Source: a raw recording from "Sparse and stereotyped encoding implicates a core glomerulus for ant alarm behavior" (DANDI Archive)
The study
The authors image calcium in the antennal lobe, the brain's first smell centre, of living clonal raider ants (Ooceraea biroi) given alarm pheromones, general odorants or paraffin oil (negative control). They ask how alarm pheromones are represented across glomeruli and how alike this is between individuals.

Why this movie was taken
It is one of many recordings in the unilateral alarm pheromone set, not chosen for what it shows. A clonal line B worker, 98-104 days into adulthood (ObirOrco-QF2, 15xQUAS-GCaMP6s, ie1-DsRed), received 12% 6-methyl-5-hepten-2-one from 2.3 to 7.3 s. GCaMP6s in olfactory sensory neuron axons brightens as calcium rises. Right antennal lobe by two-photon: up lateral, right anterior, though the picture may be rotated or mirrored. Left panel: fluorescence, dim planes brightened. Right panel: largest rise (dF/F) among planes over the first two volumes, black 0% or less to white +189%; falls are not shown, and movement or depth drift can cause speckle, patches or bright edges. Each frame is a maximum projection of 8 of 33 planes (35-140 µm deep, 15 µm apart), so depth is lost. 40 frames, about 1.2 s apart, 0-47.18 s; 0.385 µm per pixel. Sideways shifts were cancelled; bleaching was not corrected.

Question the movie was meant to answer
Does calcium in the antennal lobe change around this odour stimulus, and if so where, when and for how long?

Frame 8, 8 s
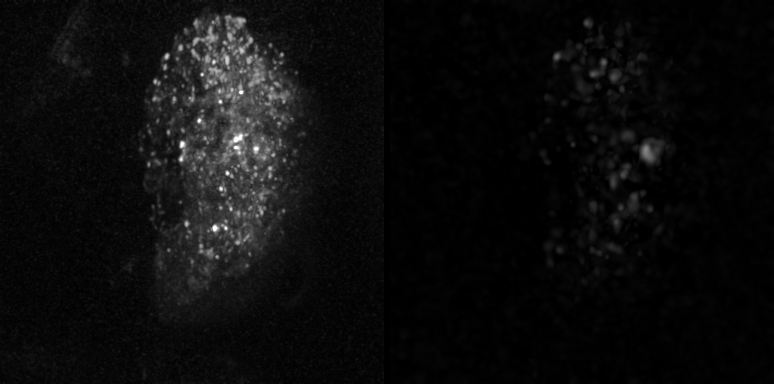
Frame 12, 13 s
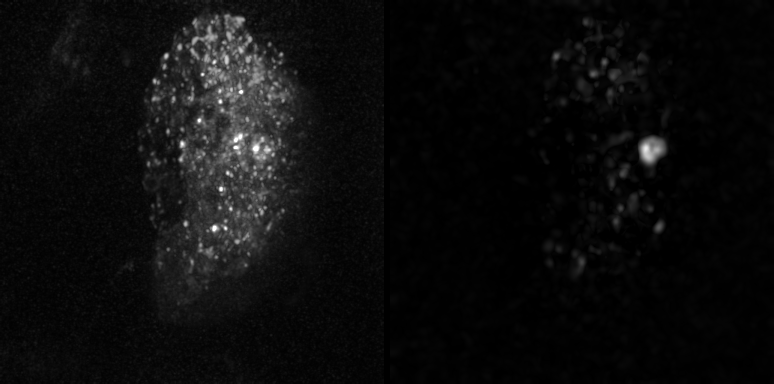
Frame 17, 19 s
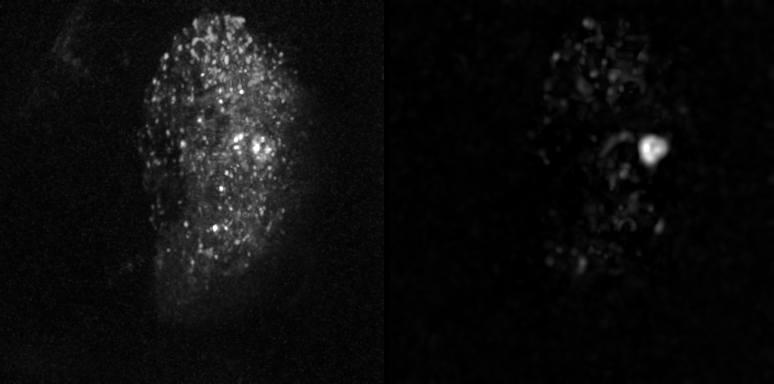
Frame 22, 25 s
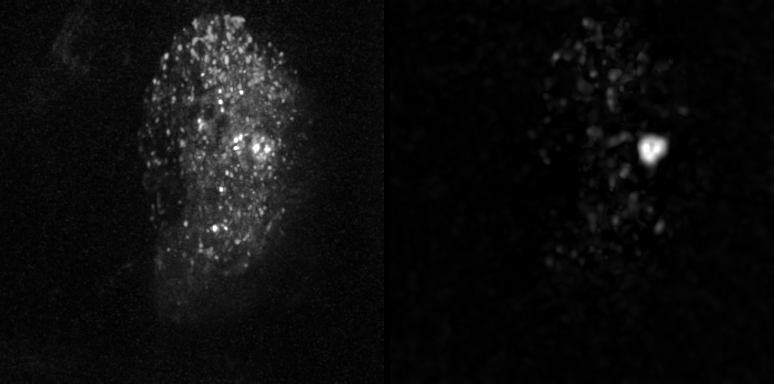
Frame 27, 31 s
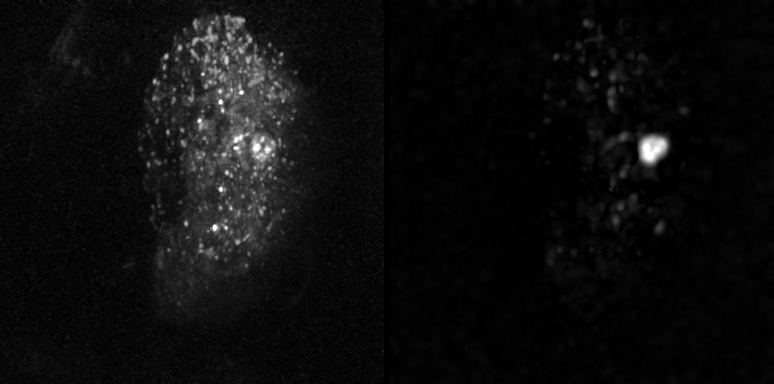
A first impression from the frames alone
Sensory terminals load with calcium for about 15 s and stay loaded about 40 s after a 5 s odour pulse. Seen: a compact patch emerges at 7-8 s, strengthens in every volume to about 17 s, steps up to about 22 s, holds until about 39 s and is still high at 47 s. The beads at the same place brighten in the fluorescence. Established: GCaMP6s decays over seconds at most after brief firing. Inference: calcium entry must continue, through lingering odour in the arena or sensilla, slow receptor or odour-binding kinetics, or a presynaptic persistence mechanism. The notes report the same slow course in this ant's repeat and strong, lasting single regions in two other ants, so chance is unlikely. A tonic input to one glomerulus would suit a signal that must keep an ant alarmed after the plume passes, but that is a guess.

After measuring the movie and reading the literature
One ant smell-centre spot stays lit after odour
After a 5-second puff of one alarm scent, a small patch in the ant's first smell centre brightened slowly and stayed bright to the end of the 47-second recording, in four trials from what appear to be two ants, but whether the scent itself lingered at the antenna was not measured.

What could not be tested comes first. Odour at the antenna was never measured, and there was no oil control or dose-matched second odour in the same ant. The recording stops at 47 s. The cause of this response is therefore open.

What is seen is solid. A patch about 10 um wide, the size of a glomerulus, starts to brighten as a nominal 5 s pulse of 6-methyl-5-hepten-2-one ends. It reaches half its height at 12 s, stays high from about 18 to 38 s, and is still at 75-79% of its peak at 47 s. Raw fluorescence rises 2.18-fold relative to the lobe, where no other place exceeds 1.50. The lobe itself dims, and the patch does not follow tissue drift (r = 0.08).

The patch stays above half its peak in 4 of 4 movies of this odour. These come from two ants, not three: two files listed only as 'another subject' show the same tissue (match 0.88, against 0.08-0.13 between different ants). Three trials are clear. The fourth starts with the patch already bright and drifts heavily, so it is weak. A bright start could be carry-over or a focus change.

Several measurements went against a stronger reading. The display clips, flattening the plateau, and an early shift spoils the baseline. In the second ant two touching spots seemed to have different time courses, which would have argued against a shared odour tail. Their traces follow drift (r = -0.79 and 0.80), and their raw ratio hardly moves (0.82-1.06), so I withdraw that argument. Projection and baseline choice could make such fine detail. They could not make a two-fold raw rise confined to one patch in repeated trials.

The contrast with another pheromone helps a little. In the same ant a weak dose of 4-methyl-3-heptanone lit a different spot by 7 s, which fell to 40% of peak; in another ant a 12% dose fell to 7%. The rig and indicator thus permit faster responses. But odour, dose, glomerulus and animal all vary, with one movie each. Late onset is ordinary here, given the delay and time windows in the companion methods.

Lingering odour read by a sensitive receptor is the most economical cause. Slow receptor kinetics, as in the fly neuron that fires for minutes after half a second of odour, remain possible. The tonic alarm signal is a guess. The source paper could not be opened and may already show this trace. I judge it a new case of a known kind, of low to modest interest.

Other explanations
1. Odour tail from vial, tubing or cuticle, read by a sensitive receptor: now the leading cause (about 60%). For: 12% source, other odour also outlasts the pulse. Against: continuous 600 mL/min airflow in the companion paper and fuller decay of 4-methyl-3-heptanone; neither excludes it.
2. Slow receptor or sensillum clearance (about 20%). For: known in flies. No test here.
3. Slow or locally saturated GCaMP6s (about 8%). Against: decays in other spots of the same line. Local saturation not excluded.
4. Presynaptic or network persistence (about 4%). Untested.
5. Depth drift or baseline shift (about 4% for the main patch). Against: checks. For: a shift at frames 1-3; drift demonstrably shapes the dF/F in the second ant (r = -0.79 and 0.80 in rec_15999888; -0.94 in rec_15999921).
6. Projection, averaging, clipping or excerpting (about 4% as whole cause). Maximum projection of 8 planes and maximum dF/F over planes can switch planes, merge neighbours in depth and favour rises over falls; clipping flattens the top; two baseline frames are fragile; the 47 s clip hides the end. These could produce the fine shape and the edge spots, but not a 2-fold raw rise confined to one patch in repeated trials.
7. Carry-over between trials. The bright start of rec_15999921 could be a leftover response from an earlier trial, or a change in focus or gain; trial order and interval are unknown.
8. A tonic alarm signal: a guess, no behaviour recorded.

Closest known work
NEAREST OPENED: PMC4735300 (excerpts). In Drosophila, a 0.5 s pulse of methyl 2-propenoate leaves the Or42b neuron firing for several minutes, and methyl propionate for nearly 220 s; receptor specificity argued against residual odour. Same: odour-specific response in one sensory channel that long outlasts the pulse. Differs: fly, spikes, receptor known, strong immediate onset instead of a slow climb, and a control for residual odour that is missing here.
PMC2841603 (excerpts): Camponotus fellah glomeruli return to baseline over several seconds, some with a prolonged tonic component. Second-order neurons, 1 s pulses.
PMC11265976 (opened): same ant line and method; 3-hexanone responses in PGb decline more slowly in old ants. Other odour; no 40 s plateau in the passages read.
PMC4994068 (excerpts): intense odour gives sustained fly sensory firing and prolonged presynaptic calcium, measured 1.5 s after the pulse.
PMC5960692 (excerpts): prolonged calcium in fly sensory axons.
PMC9941220 (excerpts): clonal raider ant alarm behaviour.
PMC10334690: could not be opened.
LEFT AS NEW: only that such a lasting, slowly rising signal is seen in ant sensory terminals for 6-methyl-5-hepten-2-one (4 of 4 trials, 2 ants), if the unread source paper does not already show it.

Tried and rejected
- Two neighbouring glomeruli with different kinetics in one trial (my first draft's main argument against an odour tail): withdrawn. Drift correlation and an almost unchanged raw ratio.
- Three ants: withdrawn. Texture shows two.
- 2.4-6 s signal as an early response: rejected.
- Step at 17-22 s as an event: not supported.
- Bleaching and drift as the source of the main patch: rejected.
- A response to 0.75% 4-methyl-3-heptanone at (260,150): at most 31% with the raw panel flat (0.89-1.04), within movement noise.
- Edge spots (273,140) and (272,149) as separate glomeruli: undecided; depth is lost and texture correlations are -0.64 and -0.38.
- Bright start of rec_15999921 as proof of persistence across trials: undecided.
- Searches used: 10 of 10, none of which returned the source paper.

